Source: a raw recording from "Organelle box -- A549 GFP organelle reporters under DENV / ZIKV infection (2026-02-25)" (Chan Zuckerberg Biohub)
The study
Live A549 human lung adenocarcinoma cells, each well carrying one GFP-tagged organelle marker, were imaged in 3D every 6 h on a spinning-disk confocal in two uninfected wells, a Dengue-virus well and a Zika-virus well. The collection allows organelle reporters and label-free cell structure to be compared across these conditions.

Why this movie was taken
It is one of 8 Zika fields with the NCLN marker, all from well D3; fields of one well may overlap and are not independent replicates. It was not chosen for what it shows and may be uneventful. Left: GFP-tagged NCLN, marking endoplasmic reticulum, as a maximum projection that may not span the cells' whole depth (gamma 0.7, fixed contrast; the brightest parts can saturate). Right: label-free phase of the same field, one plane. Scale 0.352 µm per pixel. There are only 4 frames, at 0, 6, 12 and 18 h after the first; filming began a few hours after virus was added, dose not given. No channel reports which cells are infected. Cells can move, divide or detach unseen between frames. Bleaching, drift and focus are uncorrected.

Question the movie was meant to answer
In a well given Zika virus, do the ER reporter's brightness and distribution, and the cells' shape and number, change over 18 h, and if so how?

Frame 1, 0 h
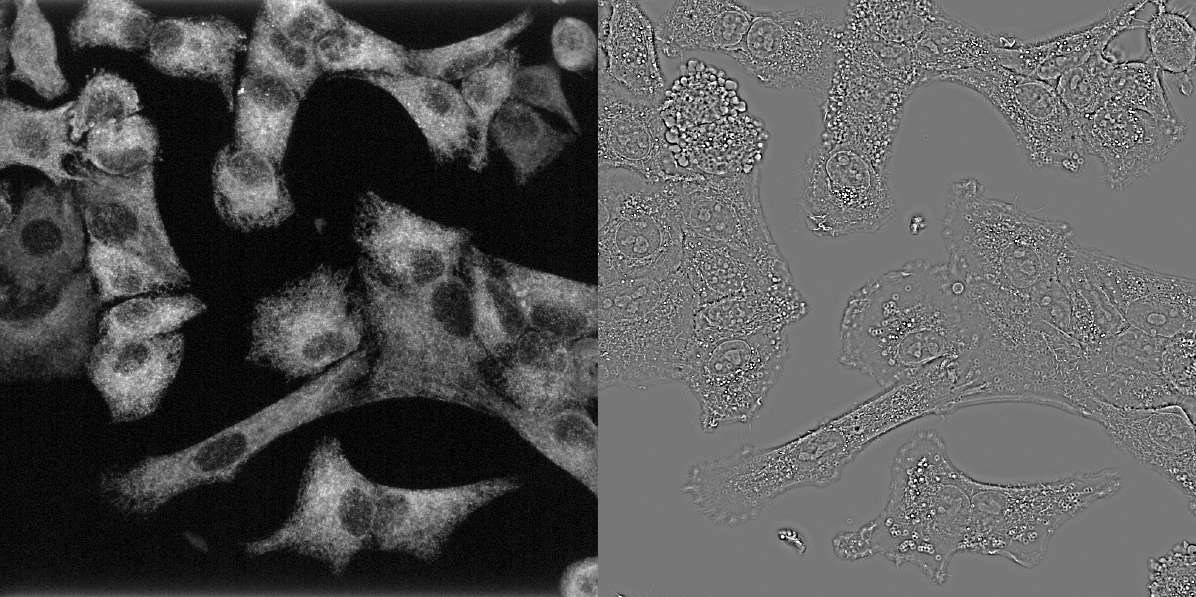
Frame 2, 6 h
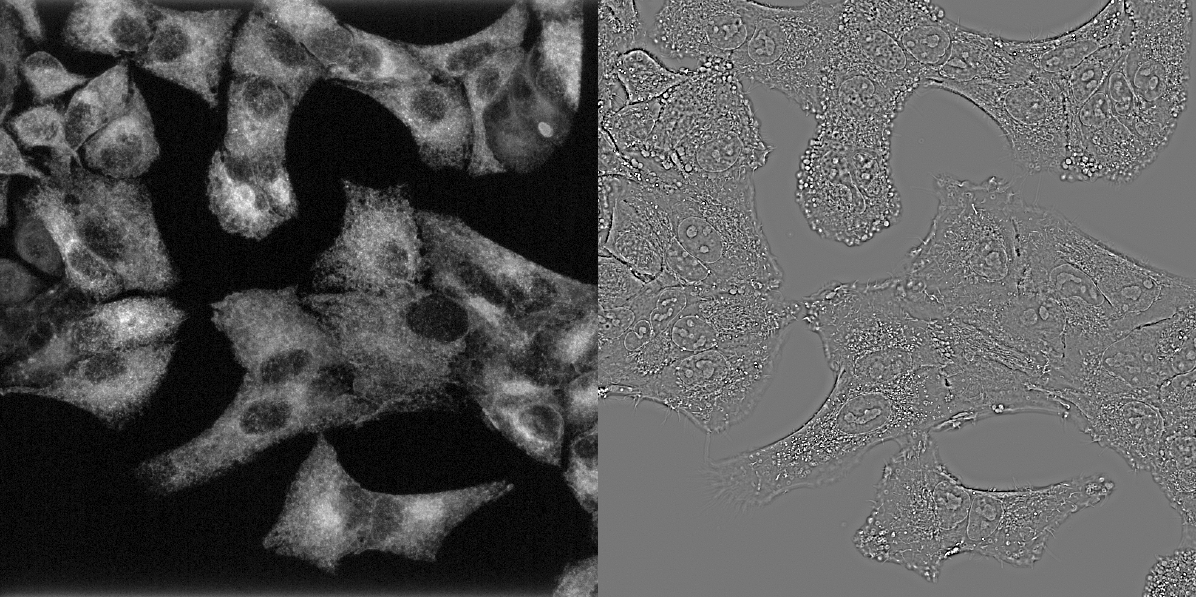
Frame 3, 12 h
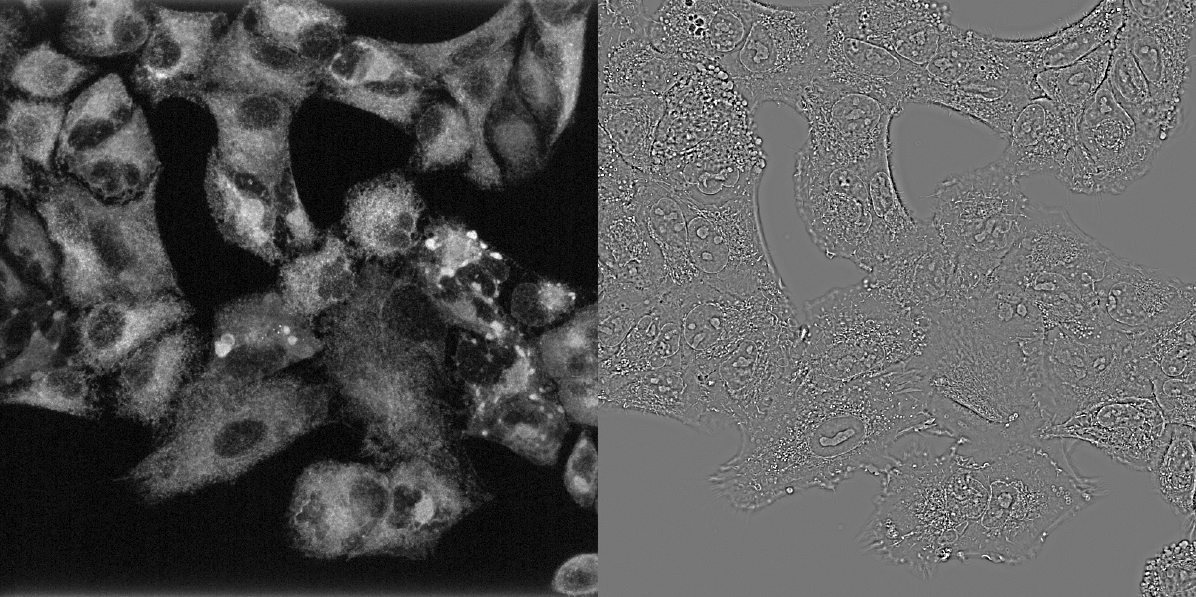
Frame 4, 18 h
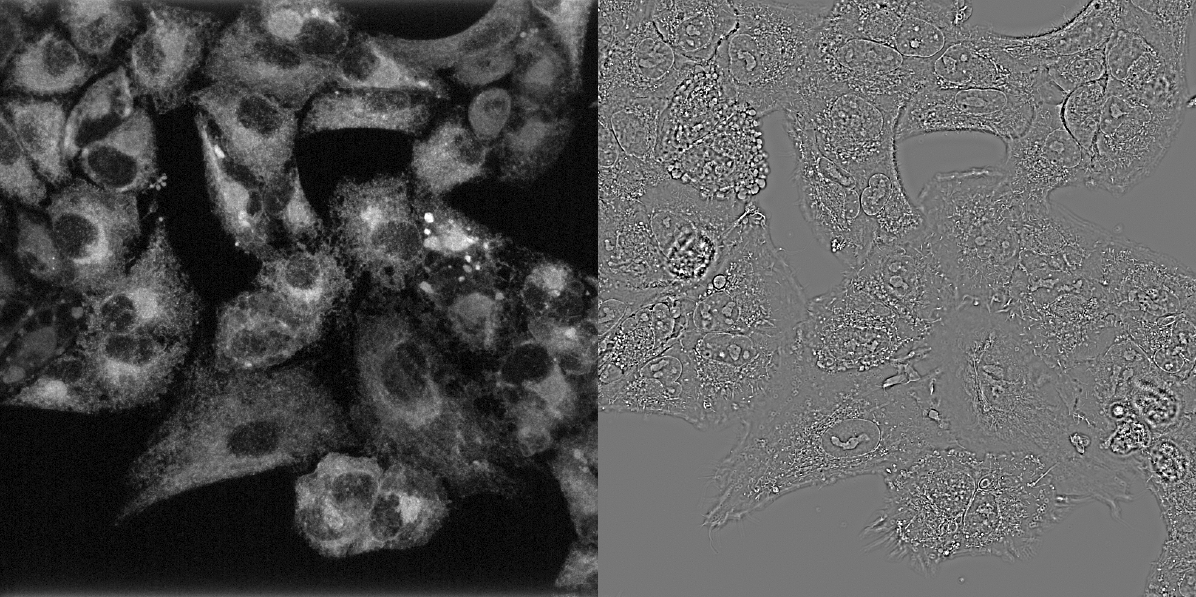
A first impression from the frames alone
Globule-bearing cells may be lost rather than recovering: refractile bodies appear where they lay. At 12 h the lower right-central cells hold bright NCLN globules beside reporter-poor pockets while phase still shows mostly attached cells. At 18 h the globules there are fewer, and phase shows a cluster of rounded refractile bodies in about the same place. The notes read the decline mainly as possible convergence or smoothing of the ER. Death or detachment of the most affected cells would also lower the globule count, and would make globules a candidate pre-death state. The upper right-central cell keeps its globules without rounding, so the link is not obligatory. The co-location is seen; that these are the same cells is inference.

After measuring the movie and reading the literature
ER globules fade where rounded bodies appear
In one Zika-exposed well, rounded, dead-looking bodies replaced about 2 of 8 cells that had bright clumps of an ER protein, while about 6 stayed attached and some of those lost their clumps, so the clumps are not shown to foretell death.

Tests that could not be run come first. Fate needs continuous tracking, and labels for death, infection and nuclei; this file has four frames 6 h apart and none of these. The one test of association available went against a link: bodies lie no closer to 12 h globules than the spread of spots over the cells would readily give (2 of 4 within 30 px, 1 expected).

What is seen. In the lower right-central box strong globules go 0/1/6/1 (1/4/12/3 at a softer threshold) while just above they hold at 13 then 11 (16 then 13) from 12 to 18 h, so field-wide bleaching or focus is not the cause. Three mottled bodies of about 14 µm appear at 18 h.

Whose bodies? At 12 h cell B is flat and carries most of the globules; C is contracted with few; D is contracted with none obvious. At 18 h a flat nucleus of similar size lies at the same height, 42 px to the right, beside a juxtanuclear mass and without globules. C has gone and a GFP-rimmed body sits there. I infer that B survived and C rounded, but B's identity is uncertain. A further body on the left arose over globule-free cells; ZIKV_4, an overlapping field, shows that same body.

Counts. By eye, 12 to 18 h, 1 of 5 globule-bearing sites in the main field and 1 of 3 in ZIKV_6 were replaced by a body; 6 of 8 kept an attached cell, two of them without globules. ZIKV_6 also has one probable 6-12 h case, a GFP-bright refractile sphere where a globule-bearing cell lay. Dengue has blebbed dying cells without prior globules. Two uninfected fields show neither by eye, though the spot-cluster measure reaches 8 in one of them at 0 h, equal to the Zika value at 18 h. All Zika fields are one well.

Could the data processing produce it? Single-plane phase and a shallow GFP projection could make a body appear or look GFP-poor; they do not readily explain local globule loss.

Context. There is no source paper. The nearest opened result is Zika-induced rounding of A549 cells from about 24 h, with apoptotic shrinkage in RIG-I-deficient A549 and perinuclear ER condensation. Eight searches found no report tying ER globules to cell fate, which is not proof of absence.

Conclusion. Observation confirmed. Loss of some globule-bearing cells is plausible; a pre-death state is not established, and cause and mechanism are untested.

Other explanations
(1) Globule loss is mainly death of globule-bearing cells, as the first reader proposed (about 20%). For: C's site; in ZIKV_6 a globule-bearing cell near (410,160) at 6 h is followed by a GFP-bright refractile sphere at (397,163) at 12 h (0.537 vs ring 0.217) and a dim body nearby at 18 h (0.220 vs 0.172), and a middle globule cell at 12 h is replaced by a body at (395,110) with no GFP excess (0.184 vs 0.185). Against: 6 of 8 globule-bearing sites keep an attached cell; distances no closer than chance would give; at least 1 of 4 bodies, and perhaps 2, lie over globule-free cells.
(2) Bodies moved in or settled on live cells (about 17%). For: weak GFP, three cell-sized bodies but only about two candidate donors, field edge close. Against: two contracted cells there at 12 h.
(3) Mitotic rounding (about 2%): mottled clustered bodies differ from smooth round cells in controls.
(4) Focus, projection depth or display (about 1% for the whole). Single-plane phase can make a body appear by focus, and the GFP projection can miss raised material; neither readily removes globules from one patch while those above remain.

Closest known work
Nearest, PMC9431523 (opened, passages): Zika-infected A549 at MOI 1 lose impedance from about 24 h post infection as cells round, detached about 60 h. Same: cell line, virus, rounding. Differs: bulk, no ER reporter or single-cell fate. Left as new: only the unproven pairing of NCLN globules with varied single-cell fates.
PMC7349056 (opened, passages): low-dose Zika leaves wild-type A549 confluency unaffected over 6 days; RIG-I knockouts shrink, bleb and die. Same: death morphology. Differs: no ER reporter; it warns that death of wild-type cells is not inevitable.
PMC7708840 (opened, passages): Zika makes a dense perinuclear ER crescent in U87 cells. Same: perinuclear ER condensation. Differs: no discrete globules or fate in the passages read.
PMC9640912 (opened, no match for aggregate, punctate, death or rounding terms; abstract): live ER reporter in dengue infection. Differs: virus, and no globule-death link found by those words.
PMC7838309 (abstract only): Zika ER stress and apoptosis in trophoblasts. PMC1087855 (abstract only): GFP-Nit1 aggregation before plant cell death.

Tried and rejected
First refractile detector (threshold 34) missed the visible bodies, so its null was discarded. At 22 it found all four main-field bodies, but also bubbly edges, vacuoles and mitotic-like cells, including in controls; counts not used. Its picture stopped at 64 hits; remaining control frames were viewed directly. Whole-field globule counts are no lower in controls (e.g. 62/56/21/38 uninfected) because texture is counted.
Clustering (most spots within 45 px): main 4/2/11/8, ZIKV_6 3/14/14/8, dengue 6/4/4/4, uninfected 8/5/3/4 and 3/4/3/4. The Zika peaks are higher, but one uninfected field reaches 8 at 0 h, equal to the Zika 18 h values; by eye that field has no such globules. So control absence rests partly on judgement.
GFP-phase registration, wider search: best offset 6-8 px vertical, a gain of only 0.7-1 point of agreement over zero; uncorrected, so co-location is good to about 10 px. ZIKV_3, DENV_3 and two control movies were not opened (limit of five).

